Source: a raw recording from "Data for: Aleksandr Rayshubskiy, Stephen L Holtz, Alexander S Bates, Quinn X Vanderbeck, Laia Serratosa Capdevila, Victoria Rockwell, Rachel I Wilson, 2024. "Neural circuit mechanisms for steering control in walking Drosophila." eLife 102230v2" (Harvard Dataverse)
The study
The paper concerns neural circuits for steering in walking flies. This collection holds 177 two-photon trials of the central complex from four experimental and four control flies, apparently made to test how stimulating P-EN1 neurons affects E-PG compass neurons; this purpose is inferred from file labels.

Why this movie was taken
It is one trial of experimental fly 22, not chosen for its content. Inferred genotype: GCaMP6f in E-PG neurons (60D05) and the ATP-gated channel P2X2 in P-EN1 neurons. Top: green is channel 1 (inferred GCaMP6f), magenta the red detector (source unknown). Bottom: green dF/F of the same field, black-red-yellow-white for 0 to 1.9, relative to each pixel's 20th percentile. 250 frames, 0.2421 s each, cover 0 to 60.5 s. Inferred puffs (presumably ATP): 8.5, 10.7, 10.9, 32.8, 43.0 and 54.5 s; dose and site unrecorded. Each frame averages 3 volumes of 16 planes, so depths overlap; spatially smoothed, no motion correction, so brain movement can change dF/F. The neuropil is unnamed (possibly the ellipsoid body seen obliquely) and may leave the field. Scale and orientation unknown; walking not shown.

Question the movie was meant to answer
Does green calcium signal change in level or position during the trial, and does any change relate to the logged pulses?

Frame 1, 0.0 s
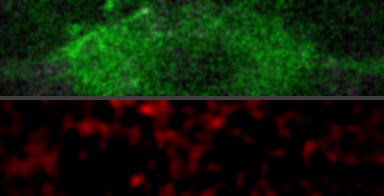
E-PG neurons are the fly's compass cells: their dendrites tile the ring-shaped ellipsoid body, and from other work, local excitation and broad inhibition normally confine their activity to one "bump" that tracks heading. E-PGs excite P-EN1 neurons in the protocerebral bridge, and P-EN1s project back to the ellipsoid body shifted by about one sector, so when the fly turns, the more active side pushes the bump around the ring. Here P-EN1s probably carry P2X2, a cation channel that flies otherwise lack, so puffed ATP should depolarize them. E-PG calcium, read by GCaMP6f, would then report whether the bump jumps, grows or fades.

No puff has been logged yet, so this is baseline. The E-PG arbors form a broad arch around a dimmer centre, consistent with an ellipsoid body seen obliquely, though its identity is uncertain. One flank and a thin process along its margin are brighter, but raw brightness mixes calcium with sensor expression and arbor density. Relative to each pixel's own baseline, only weak, scattered patches rise, some outside the arch, and much of the brighter flank is near its low level. The E-PGs therefore show no clear bump now; the patches are probably mostly noise, and activity could be weak or outside the imaged depth.

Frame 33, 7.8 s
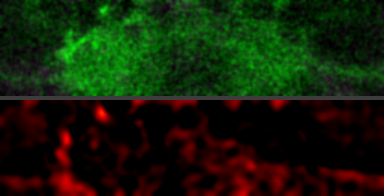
The E-PG neurons still form no clear bump in the last second before the first logged puff, so any later response starts from a weak, unsettled baseline. The strongest apparent rises, at 5.1 and 7.8 s, trace the arch's outer edge, a small bright spot beside it and the thin process leaving the opposite flank. All three have shifted slightly the same way, and the rises are nearly gone at 6.6 s when the tissue is back in place. That pattern fits the brain moving, bringing labelled arbors over normally dim pixels, better than calcium entering one sector.

The weaker rise at 7.8 s on the inner side of the opposite flank could have the same cause, though a small calcium increase there cannot be excluded. The movement probably comes from the living fly's muscles or gut; walking is not shown. A genuine P-EN1-driven response should instead fill a sector of the arch and outlast such shifts.

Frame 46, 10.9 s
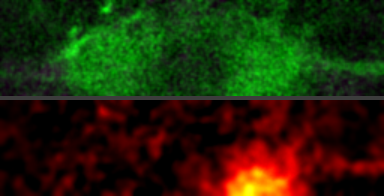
The E-PG neurons now concentrate calcium in one sector, on the flank opposite the brighter-margined one, as a compass bump would. A faint focus at the cropped edge there flickers up at 8.3 s and has sunk back by 8.5 s. Within a frame or two of the 8.5 s puff, dF/F at that edge climbs from about 0.2 to 0.6 by 9.0 s and stays mostly near 0.5 through 10.4 s, then jumps to about 0.9 by 10.9 s. The tissue shifts briefly at 9.0 s, but similar shifts at 5.1 and 7.5 s brought no such rise, and the activity persists once the tissue is back, so calcium explains both steps better than movement. The other flank stays near its low level. The weak rise there at 7.8 s now looks more like early activity than I allowed.

Both steps come soon after puffs, the second within a frame or so of the 10.7 s puff, fast enough for P2X2-depolarized P-EN1s to excite E-PGs synaptically. The faint activity before 8.5 s means the first puff may have strengthened a weak bump instead of creating one, and the fly's own movement or arousal could have contributed. The peak meets the field's edge, so its centre may lie outside, and no travel around the ring can yet be claimed.

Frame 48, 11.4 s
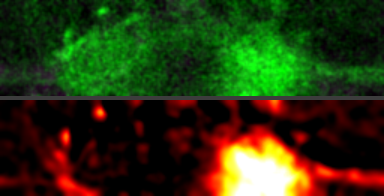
The E-PG neurons in the already active sector keep loading calcium, so their bump strengthens in place instead of jumping elsewhere. dF/F there climbs at 11.2 s, while the arch barely moves, and by 11.4 s tops the display scale in the sector's core, about a quarter of its active area, with raw GCaMP clearly brighter too. By 11.4 s the brain has shifted, which probably explains the new rises along the opposite margin, its small spots and the displaced process. That shift carries tissue toward the cropped edge, yet activity spreads away from that edge, so movement alone cannot explain the growth.

The climb continues about half a second after the 10.9 s puff. Lingering ATP on P2X2, E-PG–P-EN1 recurrent excitation and GCaMP6f's lag could all contribute, but a spontaneous surge remains possible. The opposite flank's interior dims, as broad inhibition would predict, though the shift could do this too.

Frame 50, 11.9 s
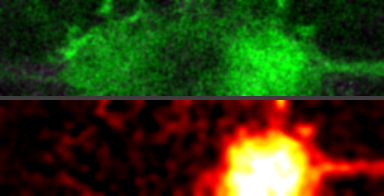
The E-PG neurons drive their bump to its peak in the same sector rather than passing it around the ring. Its small displacement matches that of the arch margin and the emerging process, so the tissue moved while the active sector did not. Between 11.4 and 11.7 s calcium still grows, mainly deeper in the flank, where mean dF/F rises from about 1.0 to 1.4; the core is clipped at the display ceiling, but raw GCaMP also crests at 11.7 s and eases slightly by 11.9 s. GCaMP6f decays within a few hundred milliseconds, so a level still this high a second after the 10.9 s puff probably requires continued calcium entry, from lingering ATP drive through P-EN1s or E-PG–P-EN1 recurrence.

The process beside the active sector stays elevated as it moves, while the opposite margin's rises vanish. I probably credited too much of that process's change at 11.4 s to displacement: it may be E-PG neurites carrying the same activity. The opposite flank remains low, consistent with broad inhibition, but its faint flicker cannot demonstrate suppression.

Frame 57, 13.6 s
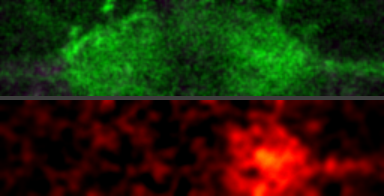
The E-PG bump is now fading where it formed, with no sign of being handed to neighbouring sectors. dF/F drops below the ceiling over most of the sector by 12.1 s, holds roughly level until 12.6 s, then falls to a moderate residue by 13.6 s, while raw GCaMP dims and the arch stays nearly still. This confirms the downturn suspected at 11.9 s. The outgoing process and adjacent neurite-like spots fade too, supporting shared E-PG activity.

A decline this slow and stepped outlasts GCaMP6f's own decay, so E-PG firing probably wanes gradually. No new puff is logged, so clearance of ATP could be withdrawing P-EN1 drive. Lower locomotor drive could also shrink the bump, as known from other work.

The opposite flank shows no rise beyond flicker, so weaker inhibition has not let a second bump appear. Signal near the cropped edge falls as well, arguing against a simple slide out that way, though unimaged depths remain possible.

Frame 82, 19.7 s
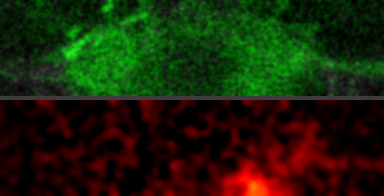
The E-PG bump did not keep fading as I suggested at 13.6 s: it settles to a moderate level for about four seconds, then its activity withdraws toward the cropped edge. From 15.6 s the strongest dF/F lies nearer that edge, though the sector stays broadly active through 17.7 s. By 18.2-18.7 s the deeper flank has dropped to less than half its level, from about 0.54 to 0.23, leaving a weak residue, a bright focus at the edge and a faint arm along the outer margin to a spot at the flank's shoulder. The edge focus persists at 19.7 s. The raw GCaMP signal dims across the vacated part while the arch outline barely shifts, so bulk movement explains this poorly.

Loss on one side with a surviving focus on the other suggests the bump is moving around the ring, partly out of view. In other work, P-EN1 asymmetry during turns shifts it this way, but the fly's turning is not shown. Local shrinkage or a depth change remains possible. No puff is logged for almost nine seconds, so ongoing circuit activity probably explains this better than a fresh ATP response. The opposite flank gains no bump.

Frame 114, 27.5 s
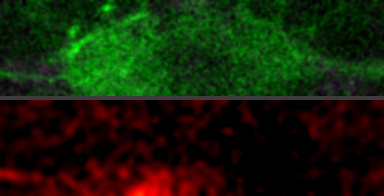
The E-PG bump now travels around the arch, giving the clearest evidence so far of a moving compass signal. The focus at the cropped edge weakens by 20.9 s, but moderate activity refills the original flank by 22.4 s, so the retreat I described at 19.7 s was temporary. Activity strengthens toward that edge by 24.8 s, centres between the flanks by 26.2 s, and reaches the opposite flank's inner side by 27.5 s as the original flank falls to baseline. Raw GCaMP shows the same exchange.

Brain movement probably explains the margin and spot rises at 23.6-24.8 s, but the tissue then shifts back against the bump's direction. As the bump crosses, a process beside the opposite flank brightens while its counterpart dims, suggesting E-PG neurites on each side share the activity.

No puff is logged in this interval, so intrinsic steering, probably asymmetric P-EN1 input during a turn, is likelier than ATP. The fly's turning is not shown, and part of the path may lie out of view.

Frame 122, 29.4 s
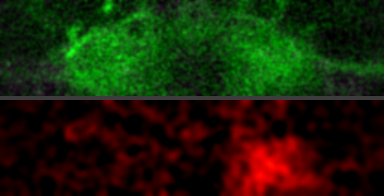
The E-PG bump reverses and returns to the flank where it first formed, so its excursion to the other side was brief. At 27.7 s calcium is weaker and spread between the flanks, with a small new focus near the cropped edge of the original flank. By 28.2 s that focus dominates and the opposite flank is near baseline. It stays near the edge until 28.7 s, then advances into the flank by 29.2 s and fills much of it by 29.4 s. Raw GCaMP brightens there while the arch barely shifts, which favours calcium over movement.

The momentary dilution fits a bump swept quickly and blurred by averaging and sensor lag, though a fade-and-reappear jump is possible. The process beside the opposite flank dims too, supporting its link to that side's E-PGs.

No puff is logged for over 18 s, so the P-EN1 asymmetry probably reversed with intrinsic steering; turning is not shown. The returned bump remains well below its peak after the 10.9 s puff.

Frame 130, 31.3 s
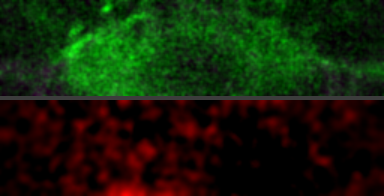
The E-PG bump leaves its original flank again and seems to reappear across the ring, so its return at 29.4 s was also brief. Calcium in that flank weakens by 29.6 s, withdraws toward the cropped edge by 30.1 s and remains as a small focus there at 30.6 s. Little distinct activity is visible at 31.1 s. By 31.3 s the flank is near baseline, while a new focus sits at the edge below the opposite flank, with weaker patches in its interior. Raw GCaMP dims on one side and brightens on the other while the arch shifts only slightly, favouring calcium over movement.

Leaving and re-entering at the same edge suggests the bump crossed through ring sectors beyond the field, but a jump or passage through unimaged depths would look similar. No puff is logged here, so P-EN1 input tied to intrinsic steering is the probable driver, though turning is not shown. This unprompted mobility means that a shift after the 32.8 s puff alone would be weak evidence for an ATP effect.

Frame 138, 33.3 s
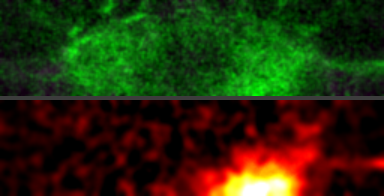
The E-PG neurons switch their activity across the ring around the 32.8 s puff, and the new bump is stronger than any since the early puffs. First, the bump arriving at 31.3 s consolidates in the brighter-margined flank, peaking around 32.1 s, which confirms the crossing I suspected. It is already waning at 32.3-32.6 s, before the puff. By 33.0 s that flank is near baseline and E-PG calcium rises at the cropped edge of the original flank; by 33.3 s it reaches the display ceiling and spreads inward. Raw GCaMP agrees and the arch barely moves. The outgoing process on each side brightens with its own flank, supporting shared E-PG activity.

A rise within about 0.2 s, in the same sector as after the 10.7 and 10.9 s puffs, fits ATP depolarizing P-EN1s that excite those E-PGs, with broad inhibition silencing the rest. Still, this bump wanders unprompted and was fading beforehand, so the amplitude is better evidence than the shift. No intermediate activity is visible, but a path beyond the field remains possible.

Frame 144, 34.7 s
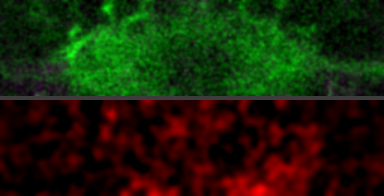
The E-PG bump collapses almost as quickly as it rose, making this response far briefer than the one after the 10.7 and 10.9 s puffs. Calcium remains at the display ceiling at 33.5 s and extends along the flank's outer margin to a neurite-like spot at its shoulder. It drops by 33.8 s and is only moderate by 34.0 s. A small focus at the cropped edge lasts to 34.5 s, then weakens to near the surrounding flicker by 34.7 s. Raw GCaMP dims too while the arch barely moves until a slight shift at the end, so movement explains little of the loss.

The fast phase approaches GCaMP6f's own decay, so E-PG firing probably dropped sharply, as expected if one puff gave P-EN1s a short ATP drive that recurrence did not sustain. Two close puffs may have prolonged the earlier plateau, but different doses or circuit state could also explain it. The opposite flank gains no clear bump, yet the lingering edge focus means activity may have partly moved out of view.

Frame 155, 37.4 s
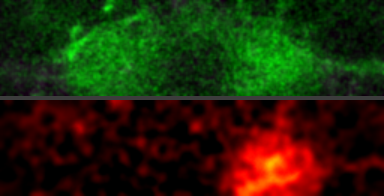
The E-PG bump rebuilds in its original flank without a logged puff, so the collapse at 34.7 s did not end activity there. Calcium recovers first at the cropped edge by 35.2 s and hovers there until 36.0 s. It then spreads inward at moderate strength by 36.4-36.9 s, and by 37.4 s it has intensified across most of the flank. Raw GCaMP brightens too, while the arch barely moves. The outgoing process is also faintly raised at 37.4 s, as E-PG neurites sharing the activity would be. The opposite flank stays at flicker level, consistent with a single bump kept by broad inhibition.

Starting at the edge suggests the bump partly re-entered from unseen sectors, but the late surge also looks like a gain in strength. ATP lingering 4.6 s after one puff is a poor explanation, since activity had already fallen. E-PG–P-EN1 recurrence, perhaps boosted by walking (not shown), is likelier. This strong, though unsaturated, unprompted rise weakens my 33.3 s argument that amplitude points to ATP; timing now matters more.

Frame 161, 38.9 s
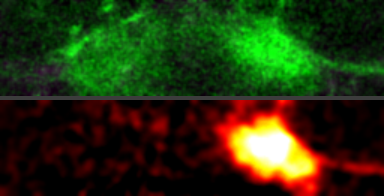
The E-PG bump surges to full strength without a logged puff, then shifts within its flank. Most of the gain comes by 37.7 s, within a frame or so, and dF/F reaches the display ceiling by 37.9 s, where the core broadly stays, apart from a small dip at 38.4 s, through 38.9 s. Meanwhile calcium clears near the cropped edge and concentrates toward the arch's outer side, so almost the whole bump is now in view. Raw GCaMP agrees and the arch barely moves, so the E-PG population has probably shifted its activity to neighbouring sectors, as modest P-EN1 asymmetry could cause.

The outgoing process and a thin neurite above the flank brighten too, while the opposite flank stays at flicker level, consistent with competition maintaining one bump.

Five to six seconds after the last puff, recurrent excitation or a change in walking or arousal (not shown) is likelier than ATP. Saturation without a puff means that amplitude, which I favoured at 33.3 s, cannot by itself identify an ATP response.

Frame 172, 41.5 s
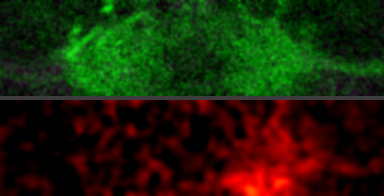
The E-PG bump holds for about two seconds, then slides back toward the cropped edge, reversing the outward shift seen by 38.9 s. dF/F stays at the display ceiling through 39.8 s, though over a shrinking core, eases to just at or below it by 40.1-40.6 s, then briefly regains it at 40.8 s, when the outgoing process is also brightest for this surge. By 41.1 s the peak has moved edgeward and calcium has returned to the strip there, which was nearly clear at 38.9 s. The main flank then drops to a weak residue by 41.5 s, leaving a moderate focus at the edge.

Because raw GCaMP rises in that strip while the flank dims and the arch stays still, the activity has probably moved to neighbouring E-PGs, some out of view, as well as weakening. The late rebound argues against a smooth fade: drive to these E-PGs was renewed just before it was lost. A late loss this fast approaches GCaMP6f's own decay, so firing in the vacated E-PGs probably dropped sharply. The outgoing process fades with them, and the opposite flank gains no bump.

No puff is logged, so intrinsic P-EN1 asymmetry is the likelier driver, though turning is not shown.

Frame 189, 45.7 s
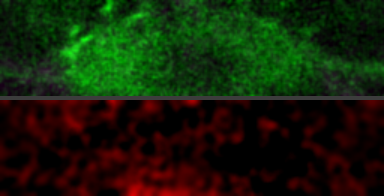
The E-PG neurons fall almost silent in view, then fire strongly in the original flank after the 43.0 s puff, in the clearest pulse-linked response yet. The puff met no visible bump: calcium had sunk to flicker by 43.0 s, though activity beyond the field is possible. The edge begins to rise by 43.3 s, and by 43.7 s dF/F nears the display ceiling there, with an arm reaching the neurite-like spot at the flank's shoulder. It has dropped to a weak-to-moderate level by 44.2 s, again a brief response, as a short ATP drive through P-EN1s would give. The layout resembles 33.5 s, but a fainter version accompanied edge activity without puffs at 18.7 and 35.2 s, so the arm probably belongs to the E-PGs serving these sectors, however they are driven. The recurring place, timing and brevity support an ATP effect better than amplitude or this shape does.

Activity then rebounds by 44.9 s, centred deeper in the flank, probably through E-PG–P-EN1 recurrence. By 45.7 s that flank is near baseline and a weak focus sits at the edge, from the opposite flank's inner side toward the centre. The arch barely moves, so the bump has probably crossed again, by an unseen path.

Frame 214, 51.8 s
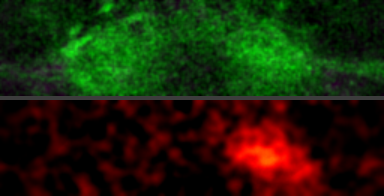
The E-PG bump completes its crossing, fades from view, then rebuilds in its original flank without a logged puff. By 46.7 s calcium has strengthened at the cropped edge, between the centre and the opposite flank, confirming the crossing suspected at 45.7 s. The process beside that flank brightens with it, again suggesting shared E-PG activity. The bump weakens and reaches slightly into that flank by 47.6 s, then sinks to flicker by 48.6 s and is still there at 49.8 s.

Activity reappears near the edge of the original flank by 50.8 s, and by 51.8 s it is stronger and centred deeper. Raw GCaMP agrees and the arch barely shifts. The gap could be passage through unseen sectors or a real drop in E-PG firing.

Intrinsic P-EN1 input is likelier than ATP almost nine seconds after the last puff. Because the bump returns here unprompted, recurring place, which I counted at 45.7 s, is weaker evidence for ATP than timing and brevity.

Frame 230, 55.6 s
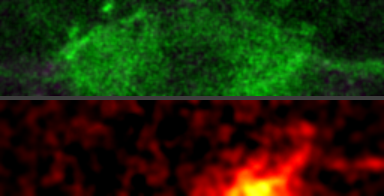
The E-PG bump decays where it was, then calcium surges at the cropped edge of the same flank after the 54.5 s puff. Activity shifts slightly inward and weakens by 52.5 s, falls to a faint patch by 53.0 s and stays weak through 54.4 s. Edge activity is climbing by 54.9 s while the previously active deeper sector stays weak; it touches the display ceiling at 55.2-55.4 s, spreads inward and brightens the outgoing process. By 55.6 s it has dropped to about two-thirds of its peak, leaving a clear arm along the outer margin to the shoulder spot. Raw GCaMP agrees and the arch barely moves.

Three single puffs have now been followed by edge activity that peaks within about a second, as ATP-driven P-EN1s exciting a fixed set of E-PGs would produce. Timing is the best support, because the bump, and a fainter arm, also visit the edge unprompted. Brevity, which I favoured at 51.8 s, still fits: about 1.1 s after the puff this response is already falling, though a little more slowly than the earlier two, which kept roughly half their peak at that delay. Some E-PG–P-EN1 recurrence could slow the decline. The bump's centre may lie out of view.

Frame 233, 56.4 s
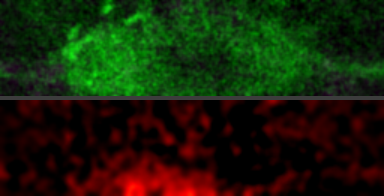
The E-PG bump leaves its original flank abruptly and reappears across the ring, so the response after the 54.5 s puff outlasts the earlier single-puff ones only modestly. At 55.9 s calcium is still clear there, somewhat weaker and spread a little deeper. By 56.1 s it has dropped to a weak, diffuse residue, and by 56.4 s that flank is near baseline while moderate activity occupies the cropped edge from the opposite flank's inner side toward the centre. Raw GCaMP shows the same exchange, and a slight tissue shift cannot explain opposite changes on the two sides. The outgoing process fades with its flank.

The final loss approaches GCaMP6f's own decay, so the vacated E-PGs probably stopped firing sharply; any recurrence slowing the decline did not hold the bump there. Waning ATP drive may have released it to intrinsic P-EN1 input, or competition may have favoured the other side. A similar crossing followed the 43.0 s puff but not the 32.8 s one, and crossings occur unprompted. Whether the bump travelled unseen or jumped remains open.

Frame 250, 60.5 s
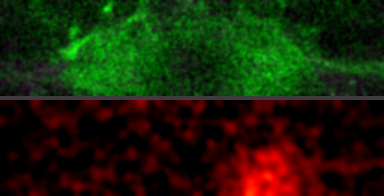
The E-PG bump fades in the opposite flank over about three seconds, then returns to its original flank as the trial ends, six seconds after the last puff. Calcium shrinks to a small edge focus by 57.1 s, spreads weakly deeper into the opposite flank by 57.8 s, and dwindles to near flicker by 59.8 s, when a faint spot appears at the original flank's edge. By 60.5 s that flank holds a clear bump below the display ceiling. Raw GCaMP brightens there and the outgoing process rises faintly, favouring calcium over movement. The original flank is especially quiet at 57.1 s, consistent with broad inhibition.

Intrinsic P-EN1 input and recurrence probably drive this return better than ATP; whether the bump passed through unseen sectors or re-formed is unclear. Across the trial, E-PG calcium clearly changes in level and position. Rises soon after several puffs suggest an ATP effect, but unprompted returns like this one prevent a firm causal claim without control trials.

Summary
E-PG compass neurons tile what is probably the ellipsoid body. In other work, local excitation with P-EN1s and broad inhibition keep their activity to one bump, which P-EN1 asymmetry moves during turns. Here E-PG calcium showed at most a faint focus before the first puff (0-8.5 s), then rose at one flank's edge by 8.7-9.0 s. It jumped at 10.9 s, peaked at the display ceiling near 11.7 s and faded to a moderate level by 13.6 s. Without puffs, the bump crossed to the opposite flank by 27.5 s, returned by 29.4 s and crossed again by 31.3 s. Activity rose in the original flank after the 32.8, 43.0 and 54.5 s puffs, then fell or moved across within about 1-3 s. It also surged there unprompted, at or near the ceiling from 37.7 to 40.8 s, nearly vanished at 43.0 and 48.6-49.8 s, and was back in that flank at 60.5 s. Activity usually occupied one flank while the other stayed low, consistent with competition, though inhibition was not measured.

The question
Partly answered. E-PG calcium clearly changes in level (13.6, 33.3 and 41.5 s) and position (27.5, 29.4 and 31.3 s), and raw GCaMP agrees while the tissue barely moves. Some changes probably relate to the pulses: strong rises follow the 10.7/10.9, 32.8, 43.0 and 54.5 s puffs within about a second, in the same flank (10.9, 33.3, 43.7 and 55.2 s). Rises at that flank's edge were larger after the puffs than after all but about 0.3% of random shifts of the puff schedule. The 43.0 s puff is the best case because visible activity was near flicker beforehand. The 8.5 s puff preceded a smaller step, from about 0.2 to 0.5-0.6, and may have strengthened a faint focus already there. Unprompted returns, including the ceiling-level surge at 37.9 s, and activity hidden beyond the field leave causation unproven in this one trial. Other trials give a mixed picture: a second experimental fly rose after both puffs that could be tested, a third fell after its four, and one control fly surged about every seven seconds without a consistent puff response. A second control showed little activity at all.

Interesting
First, the three single puffs were followed by activity at the same cropped edge, with an arm reaching the shoulder of the flank (33.5, 43.7, 55.4 s). ATP may recruit a fixed set of P-EN1s and so a fixed set of E-PGs. Confidence is moderate for timing but low for layout, because a fainter arm appeared without puffs (18.7, 35.2 s); moving the pipette, randomising puff times and omitting P2X2 would test it.

Second, activity rebuilt after two puff responses collapsed: to the ceiling by 37.9 s, and by 44.9 s. E-PG–P-EN1 recurrence or walking drive could restart the bump. Confidence is low, because parts of the ring are unseen; imaging the whole ring with walking recorded, then silencing P-EN1s, would separate these.

Third, a process beside each flank followed that flank's activity and not the other's (27.5, 33.3 s; correlations about 0.6-0.85 on the same side, negative across). These may be E-PG neurites, perhaps toward the gall, where E-PGs are known to project (PMC5440168), offering a readout when a sector is out of view. Co-activity seems likely but cell identity is less certain; sparse labelling with volumetric, motion-corrected imaging would test it.

